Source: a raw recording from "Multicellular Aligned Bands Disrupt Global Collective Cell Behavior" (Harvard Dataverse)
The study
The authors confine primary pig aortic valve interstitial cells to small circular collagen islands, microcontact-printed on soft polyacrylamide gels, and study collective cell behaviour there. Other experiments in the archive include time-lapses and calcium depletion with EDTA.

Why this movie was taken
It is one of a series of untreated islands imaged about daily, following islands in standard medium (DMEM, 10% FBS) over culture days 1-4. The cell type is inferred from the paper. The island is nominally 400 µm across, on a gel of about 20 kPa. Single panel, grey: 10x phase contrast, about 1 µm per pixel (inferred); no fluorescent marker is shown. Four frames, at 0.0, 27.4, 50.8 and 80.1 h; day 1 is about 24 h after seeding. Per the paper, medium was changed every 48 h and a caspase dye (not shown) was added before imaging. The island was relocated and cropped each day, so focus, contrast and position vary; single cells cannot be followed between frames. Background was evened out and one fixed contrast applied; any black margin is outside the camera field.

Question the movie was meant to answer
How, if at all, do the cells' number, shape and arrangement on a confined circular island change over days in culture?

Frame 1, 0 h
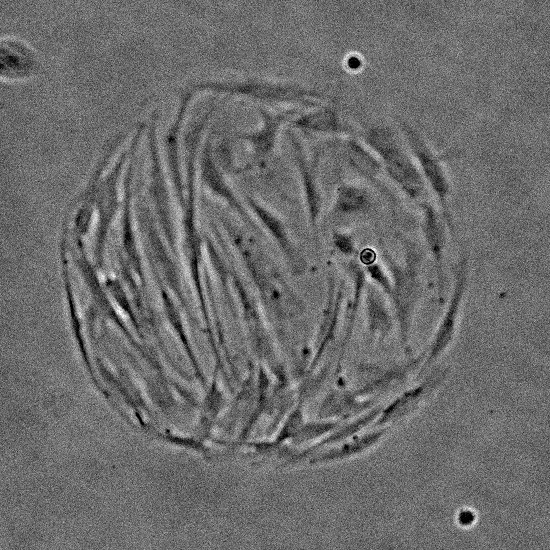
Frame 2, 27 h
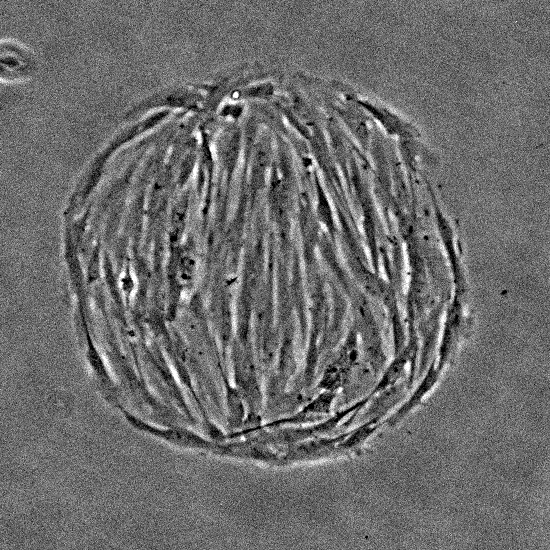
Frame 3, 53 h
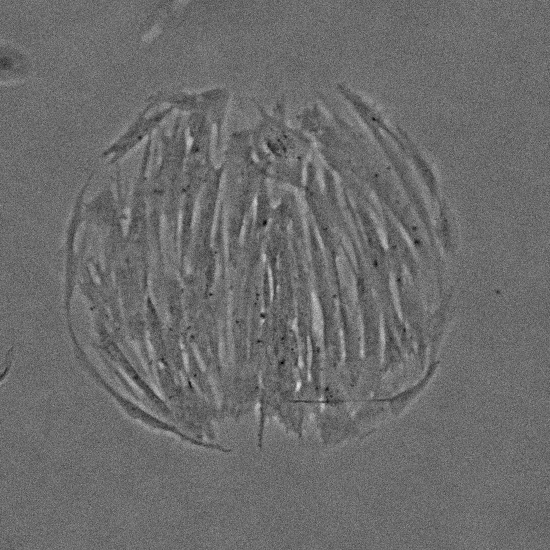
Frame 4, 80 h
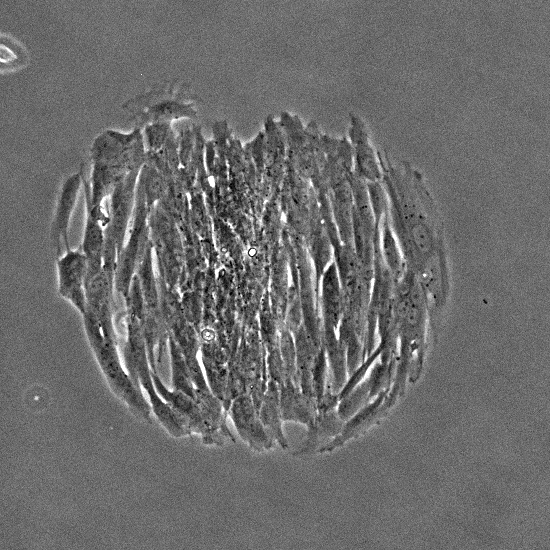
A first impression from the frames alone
A granular midline column develops along the alignment axis. At 80 h the centre is a dark, granular, poorly bordered strip elongated along the cell axis, while flank cells in the same frame are clear. The 51 h frame may show a fainter precursor, as dark specks and short bright borders gather near the midline. A strip, rather than a round central patch, suggests a link to the alignment. Possible causes are cells stacking as the sheet shortens along its axis, vacuolation or stress where tension is greatest, or secreted matrix. Valve interstitial cells are known to form aggregates and nodules in culture, so a linear thickening could be an early step, but no nodule is seen here. Focus and contrast changes prevent a simple comparison of intensity between days.

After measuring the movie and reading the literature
Grainy island centres on day 4, no column
On the fourth day the middle of all 4 heart-valve cell islands viewed is grainier than the rim, but in the island reported it is a central patch, not a proven dark column along the cells, and its cause is untested.

The tests that would settle the cause, namely thickness, nuclear layers, matrix and cell death, cannot be run on these phase-contrast frames. What can be tested is the pattern, and it only partly survives.

On day 4 the centre of this island is grainier than its rim: 1.62-fold in fine texture, with more dark spots (16.8 against 11.2 per 1000 px) and slightly less local alignment. Borders are visibly lost there, while the flanks keep long single cells with bright gaps. All 4 of 4 islands examined show the central excess on day 4 (1.62, 1.47, 1.76, 1.61). It belongs to the finest detail: at 2-5 px it falls to 1.09-1.21.

The column does not survive. In island 16 the texture is no stronger along the cells than across them (ratio 1.00, p=0.53), and it falls to flank level near the poles. The largest patch does look elongated, aspect ratio 1.46, but that shape was not tested against chance. Axial excess is found in 2 of 4 islands (12-2, 21-2) and only at finer scales. Nor is the centre darker: 1.8 against 2.2 grey levels above background here, and darker in 2 of 4 islands, on flattened images.

Timing is limited. Day ratios run 0.93, 0.81, 1.20, 1.57. Blurring day 4 to day 3 quality gives 1.19, so the last rise may be focus; day 2 cannot be reproduced that way. The same day-2 absence holds in 3 of 4 islands; in 27-1 the centre was grainy from day 1.

I infer crowding with partial overlap of cells as the likeliest cause (about 55%). Vesicles or early death, thicker single cells in the centre, and optics remain. Shortening of the sheet is not required, since 21-2 shows the patch with little retraction. No rounded nodule is seen in 4 of 4.

Nearest opened precedent: aligned myoblasts add a parallel second layer where dividing cells no longer fit (PMC10019763). Printed fibroblasts become compact and slightly thicker, and gather centrally on soft substrates (PMC8478414). The source paper, titled for multicellular aligned bands, could not be opened. What remains as new is small: a grainy centre in four untreated islands, cause unknown.

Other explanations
1. Vesicles, vacuolation, debris or early death in the centre (about 20%). For: more dark specks in 4 of 4, a few round refractile bodies. Against: few clearly dead cells. Caspase channel not shown.
2. Thin spread rim cells against thicker rounded central cells, with no layering (about 10%). For: the contrast is centre to rim, not strip to flank, in island 16. Not separable here.
3. Focus or optics as the whole explanation (about 7%). For: matched blur removes the day 3 to day 4 change in 16; 12-2 day 4 has relief-like optics; the excess is confined to the finest bands. Against: within-frame contrast in 4 of 4; absent on day 2 after matched blur in 3 of 4.
4. Secreted matrix (about 5%): no pixel evidence either way.
5. Early nodule (about 3%): no rounded phase-bright mass in 4 of 4.
Processing: division by a smoothed background and one fixed contrast could hide or alter broad darkness, so 'dark' is untrustworthy; it should not create a fine-scale centre/rim excess of 1.5 or more. No averaging or projection. Saturation is 0.3-0.6% on day 4, too little to matter for a median measure. Four frames a day apart cannot give onset. Percentages are judgement.

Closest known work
Nearest, PMC10019763 (opened): C2C12 sheets; in defect-free regions, cells dividing at high density cannot fit in the first layer and add a second with the same orientation ('parallel bilayering'). Same: crowded aligned spindle cells, gradual change. Different: unconfined myoblasts with confocal evidence; here confined valve cells and no z data. 
PMC8478414 (opened): rat embryonic fibroblasts on 344 um circles become compact and slightly thicker from 24 to 48 h; on soft substrates the sheet retracts and cells aggregate at the centre. Same: circle, condensation, centre. Different: radial boundary alignment. 
PMC10778193 (opened): same laboratory; recounts printed valve-cell aggregates with caspase and calcium by one week. No phase texture or axis. 
PMC3482191 (not opened; search openings): porcine valve-cell nodules in osteogenic medium with TGF-beta1. 
Left as new: only that a grainy centre is visible in phase contrast in 4 of 4 confined valve-cell islands on day 4.

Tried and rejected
Band-power map did not separate granules from bright borders; replaced by a local median. First axis for 12-2 day 4 (180 degrees) was wrong because of relief-like optics; band-passed gradients gave 25 degrees, matching visible cells. My earlier reading of 'mildly drawn out along the axis' in island 16, based on patch shape, is withdrawn: the permutation test gives 1.00, p=0.53. 'Three of four elongated' became 2 of 4. Link to polar retraction not supported (21-2). A check output was truncated: its 12-2 and 21-2 values were not used. Tests that could not be run: z-stack thickness, nuclear layers, matrix, caspase, refocusing, negative control. All ten searches used.

